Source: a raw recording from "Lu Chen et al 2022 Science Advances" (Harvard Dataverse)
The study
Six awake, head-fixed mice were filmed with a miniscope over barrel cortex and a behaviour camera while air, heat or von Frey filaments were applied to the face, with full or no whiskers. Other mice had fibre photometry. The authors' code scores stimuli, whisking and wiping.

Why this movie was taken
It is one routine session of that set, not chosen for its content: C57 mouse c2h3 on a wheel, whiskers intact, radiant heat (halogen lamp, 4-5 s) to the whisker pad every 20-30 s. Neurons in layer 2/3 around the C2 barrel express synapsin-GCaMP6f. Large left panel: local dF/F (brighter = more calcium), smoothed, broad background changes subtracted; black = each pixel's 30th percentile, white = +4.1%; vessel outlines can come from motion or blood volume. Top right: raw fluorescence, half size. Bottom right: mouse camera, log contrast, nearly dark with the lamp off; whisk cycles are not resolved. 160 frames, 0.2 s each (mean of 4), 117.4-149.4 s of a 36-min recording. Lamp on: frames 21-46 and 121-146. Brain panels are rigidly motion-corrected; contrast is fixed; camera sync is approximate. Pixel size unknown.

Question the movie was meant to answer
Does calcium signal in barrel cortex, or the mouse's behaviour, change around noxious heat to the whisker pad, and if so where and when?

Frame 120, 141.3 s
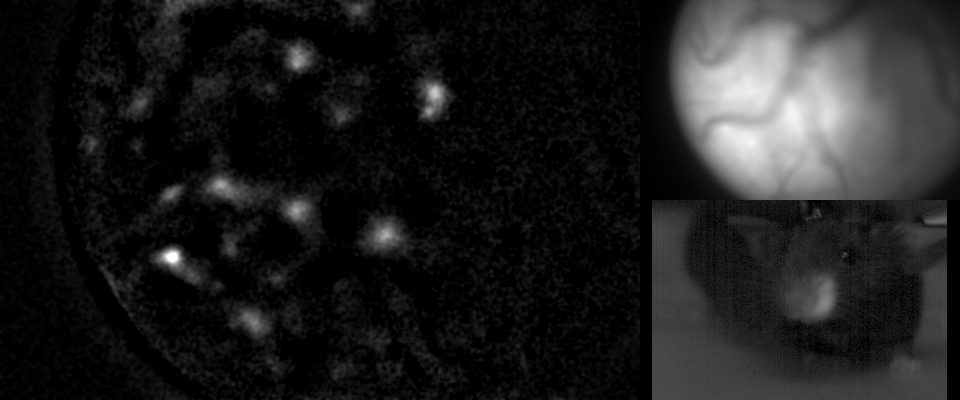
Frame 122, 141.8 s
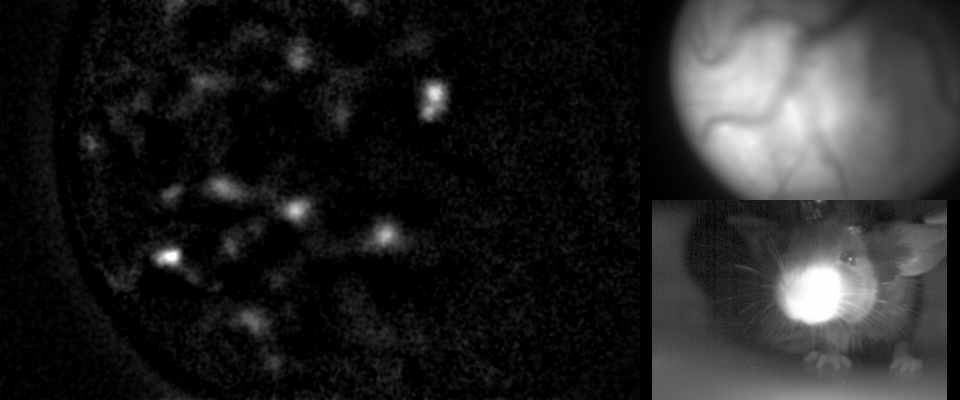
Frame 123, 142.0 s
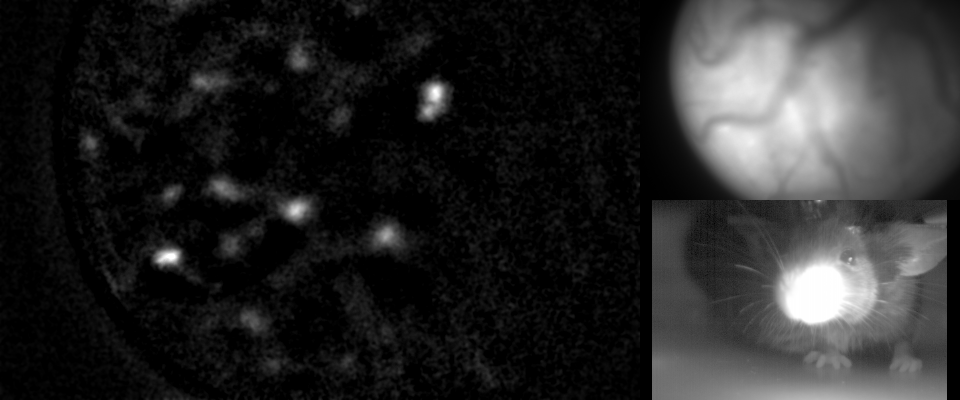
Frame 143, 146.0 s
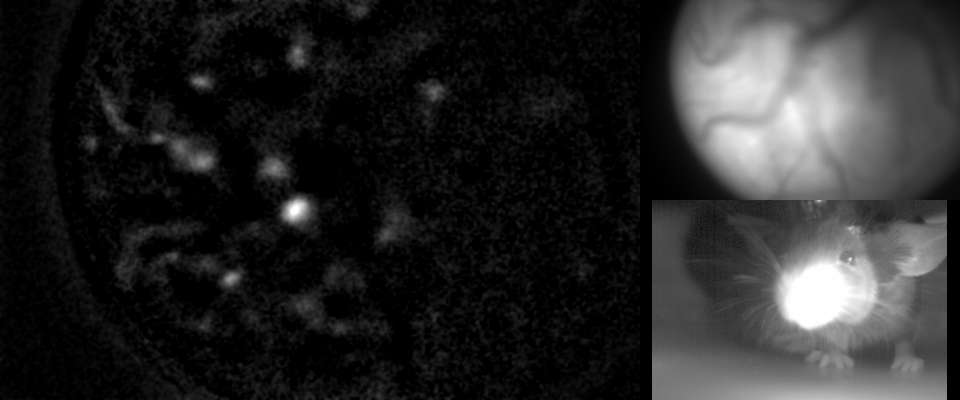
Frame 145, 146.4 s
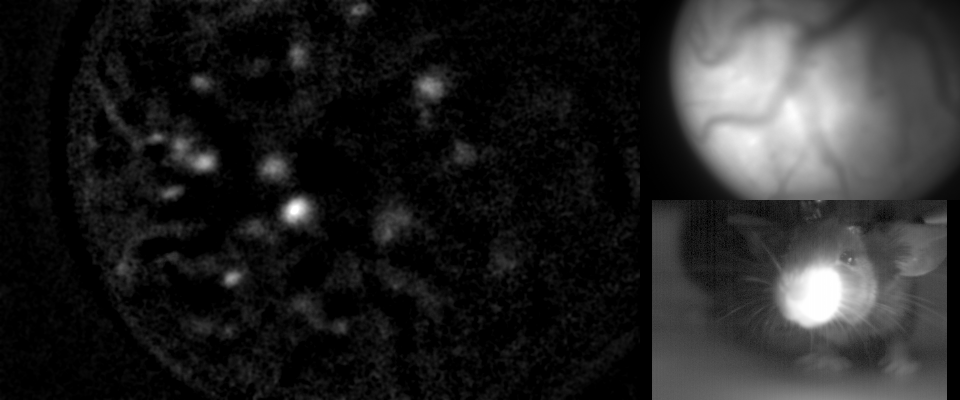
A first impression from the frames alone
One layer 2/3 site re-fires with facial movement and then locomotion, but not with the first heating. Seen: by eye, the site that brightens from about 138.9 s and forms a touching pair at 141-142 s lies at the same place as the upper group that climbs from 146.0 s and saturates during stepping. The notes gave it two names. It weakens through most of the second heating and shows no clear activity during the first, when whiskers moved but forepaws stayed down. A faint spot there near 131 s has no visible movement partner. Inference: this is the best candidate here for a movement- or arousal-tuned neuron or pair, better explained by facial or body movement than by skin heat. Locomotion and arousal are known to modulate layer 2/3. Two activations only, so coincidence is possible.

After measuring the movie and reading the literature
Neighbouring cortex spots re-fire; movement tuning untested
What looked like one pair of mouse whisker-cortex cells is at least three neighbouring light sources that brighten at different times, in two bouts, and only the second bout has a visible movement, stepping, to go with it.

First, what cannot be tested. With the lamp off, camera noise hides whisker movements of the size seen under the lamp. So whether the first bout came with whisking is unknown; only stepping-sized movement is excluded. Tuning needs the 36-minute session with measured whisking and wheel motion.

The reader saw a touching pair brighten before the second heating, fade, and return as the mouse stepped. The return is seen in 2 of 2 bouts: raw-fluorescence patterns at frames 123 and 160 match at r = 0.97, on the same pixels. But the "site" is at least three overlapping sources. Each bout opens with S1, 6-10 pixels from the pair's upper member; early and late patterns in a bout correlate only 0.53-0.61. Whole-image shift is under 0.3 pixel and the third source stays put. The spot rising at 146-147 s is S1; the pair follows. S1 also fired alone at frame 65. A blind decomposition separated two sources cleanly, not three.

Movement: 0 of 2 clear whisker movements under the lamp started a clear rise. S2 did reach z 4.0 during the first, but so do 10% of random points. S2 and S3 rises correlate with camera motion when stepping is included (r 0.44 and 0.39, p <0.01) and not when it is left out. That is one stepping bout. S1's second rise, at 143, follows a whisker movement at 142. In the same mouse with trimmed whiskers the registered site showed no focal spot during wiping, but only 14 of 72 sites match between these sessions, so this counts little.

Heat does not explain it: bout 1 starts 3 s before the lamp and fades under it.

The pattern is not special in this field: 8 of 72 sites were active in both bouts and not in the first heating, 6.1 expected by independence. Repeated order between neighbours was 9 same against 17 mixed in six movies.

Processing: the display saturates from frame 148, and 0.2-s averaging and smoothing merge neighbours, which made three sources look like one. Background subtraction and vessel changes may alter bout-2 size, but raw fluorescence shows the spots. The 32-s excerpt supplies only two bouts, so apparent tuning could be selection.

The nearest opened paper, PMC6565743, already shows that running raises many layer 2/3 cells and whisking alone few. Nothing new is established. Neighbouring sources with irregular activity, perhaps boosted by stepping, is my reading (about 60%); movement tuning remains possible (about 30%). Single-cell identity and cause are inferred. The source paper was not found.

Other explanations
(1) Movement/arousal tuning (the reader's): about 30%. For: 1 of 1 stepping bout; S2/S3 motion correlation; unseen whisking in bout 1 is possible; field-wide active fraction rises 0.14 to 0.36. Against: 0 of 2 lit whisker movements; no focal activity during face-wiping in c2h3_heat_no (max 36 v 206, diffuse strip). That silence is weak: only 14 of 72 main-movie sites match there (chance 5.4), so different cells may be in view or active.
(2) Heat response: <3%. Onset is 3 s before lamp 2, decline during lamp 2, no clear rise at lamp 1.
(3) Expectation of the lamp: about 4%. Fits the rise before lamp 2 only; no rise before lamp 1 (1 of 2), and S1 also fires at 65.
(4) Motion, vessel or processing artefact creating the spots: <3%. Raw panel z 17-64, sub-pixel shifts. Broad vessel outlines at 147-160 (background/haemodynamics, inference) may change bout-2 amplitude; non-rigid tissue shift was not measured beyond S3's fixed position.
(5) A true S1-then-S2/S3 chain: about 5% (can coexist with the others). Order repeats in 2 of 2 bouts, but neighbour pairs in six movies gave 9 same-order v 17 mixed, and S1 fired at 65 unfollowed.

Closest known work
PMC6565743 (opened), nearest: L2/3 barrel-cortex calcium imaging; 32% of cells rise at run onset, sustained for seconds, 3% at whisking onset alone. Same: area, layer, rise with running, little with whisking. Differs: two-photon, measured whisking and running, no heat. Left as new here: nothing established.
PMC9243138 (opened): heat to the whisker pad; barrel-field L2/3 multiunit activity did not increase. Same stimulus and area; differs: electrophysiology.
PMC9633707 (opened): L2/3 cells <20 um apart share whisker tuning. Differs: whisker deflection; pixel size here unknown.
PMC10263341 and PMC6331430 appeared in searches only, not opened, not relied on.

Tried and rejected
Frame-104 motion spike as trigger: also in empty background (6.42, 4.65). Drift as cause of the centre change. Special sequence: 9 same v 17 mixed. Blind NMF to isolate S3: did not. Site activity at frames 29 and 93 of c2h3_heat_no: diffuse strip. Special profile: 8 of 72 sites are active in both bouts and not in heating 1, including these three; 6.1 expected if independent. My first report's claim that bout 1 began before any visible movement is kept only for stepping-sized movement: a check shows the dark camera cannot test whisking.

